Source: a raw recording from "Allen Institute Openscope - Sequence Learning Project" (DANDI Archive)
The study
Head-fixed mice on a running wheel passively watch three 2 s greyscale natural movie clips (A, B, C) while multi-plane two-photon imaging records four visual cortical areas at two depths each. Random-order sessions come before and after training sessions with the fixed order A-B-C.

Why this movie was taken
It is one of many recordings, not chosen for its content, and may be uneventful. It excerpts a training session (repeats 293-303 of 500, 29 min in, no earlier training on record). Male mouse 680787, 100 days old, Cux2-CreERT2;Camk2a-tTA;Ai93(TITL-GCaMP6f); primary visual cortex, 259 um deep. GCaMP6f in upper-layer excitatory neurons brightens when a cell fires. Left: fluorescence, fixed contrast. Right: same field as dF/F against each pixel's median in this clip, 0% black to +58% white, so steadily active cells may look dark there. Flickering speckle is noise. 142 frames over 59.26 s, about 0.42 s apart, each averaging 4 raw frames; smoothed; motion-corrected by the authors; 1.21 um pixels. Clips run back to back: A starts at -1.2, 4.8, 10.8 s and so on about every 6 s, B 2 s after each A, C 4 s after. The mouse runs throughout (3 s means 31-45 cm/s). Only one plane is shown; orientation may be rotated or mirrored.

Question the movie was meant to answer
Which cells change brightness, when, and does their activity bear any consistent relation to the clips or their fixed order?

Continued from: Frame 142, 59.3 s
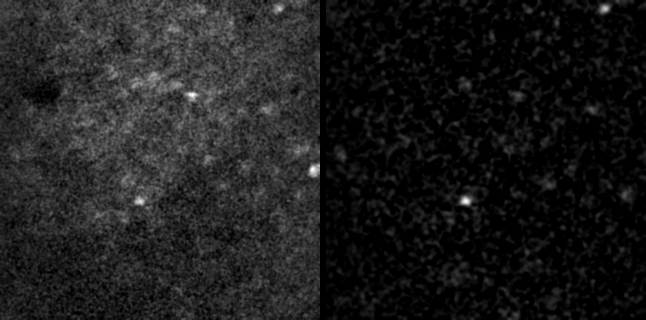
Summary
Upper-layer excitatory neurons in V1 combine visual input with local, feedback and state-related drive, while inhibition probably keeps firing sparse. GCaMP6f reports their bursts as calcium signals that rise quickly and fade within about a second. Over ten A-B-C cycles, small groups fired in turn, and their membership changed from pass to pass around a repeating skeleton. The middle neuron of the trio that opened the movie fired 0.8-1.3 s into every A, and a left-edge neuron 1.3-1.7 s into every A, ten times in ten each. The upper trio neuron joined the middle one in only some passes (17.7, 29.8, 47.9 s). Other cells ignored the clips: the central cell had long episodes at about 1-10 s and 39.5-44 s, and the above-centre neuron at about 19.8-25, 26.9-29 and 50-53.8 s, all needing repeated spiking. The sheet was nearly silent around 34.0 and 57.2 s although the mouse ran, so running alone did not sustain firing.

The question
The movie answers most of it. Many cells bear a consistent relation to the clips: 40 of 87 active sites repeated their timing across cycles more than shuffled timing predicts, while cutting the recording at wrong periods left almost none. The whole active pattern resembled itself best at about 6, 12 and 18 s. A later ordered session of this mouse, at rest, shows the same 6 s recurrence; a random-order session does not. Most locked cells were reliable in time but not in strength. A lower-right cell fired 0.3-0.5 s into B in at least six of ten passes. A cell below centre fired 0.6-1.0 s into each of the last six Bs. The upper-edge cell had two moments, late A and the onset of C, and used them variably. In other V1 recordings, natural movies likewise evoke sparse episodes that are stable in time but unstable in gain, there compared across weeks (PMC8397750), and small, variable populations represent natural images reliably (PMC7018721). Whether the fixed order matters cannot be tested here, because each clip always has the same position. Following the same cells into random-order sessions is needed; I could not match these cells securely in the one examined.

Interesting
1. The middle trio and left-edge neurons mark successive moments of A about 0.4 s apart, but with strength that varies severalfold. Fixed visual drive scaled by a fluctuating gain would explain this. Confidence in the timing is high, in the gain account moderate. Regressing single-trial amplitude on pupil, running and population activity, with A presented after B, C or grey, would test it.

2. The above-centre and central neurons have long episodes spanning clips, and the above-centre one stays visible in raw fluorescence between them (42.4 s). They may have high excitability or strong recurrent or state-related drive. Confidence in the episodes is high, in the cause low. Spike inference across the session, and recording in darkness, would test this. In other work, running-related activity of V1 excitatory cells is much weaker in darkness than with visual stimulation (PMC5030095).

3. The tissue between cells brightens by about 2.5% roughly 1 s into B on average, less over the vessel. It could be summed neuropil activity driven by B, or stray light from a bright scene. Confidence in the rise is high, in the cause low. A recording with the laser off, and subtraction of neuropil, would distinguish these. The cell timings above were measured against each cell's local background, so this rise does not produce them.

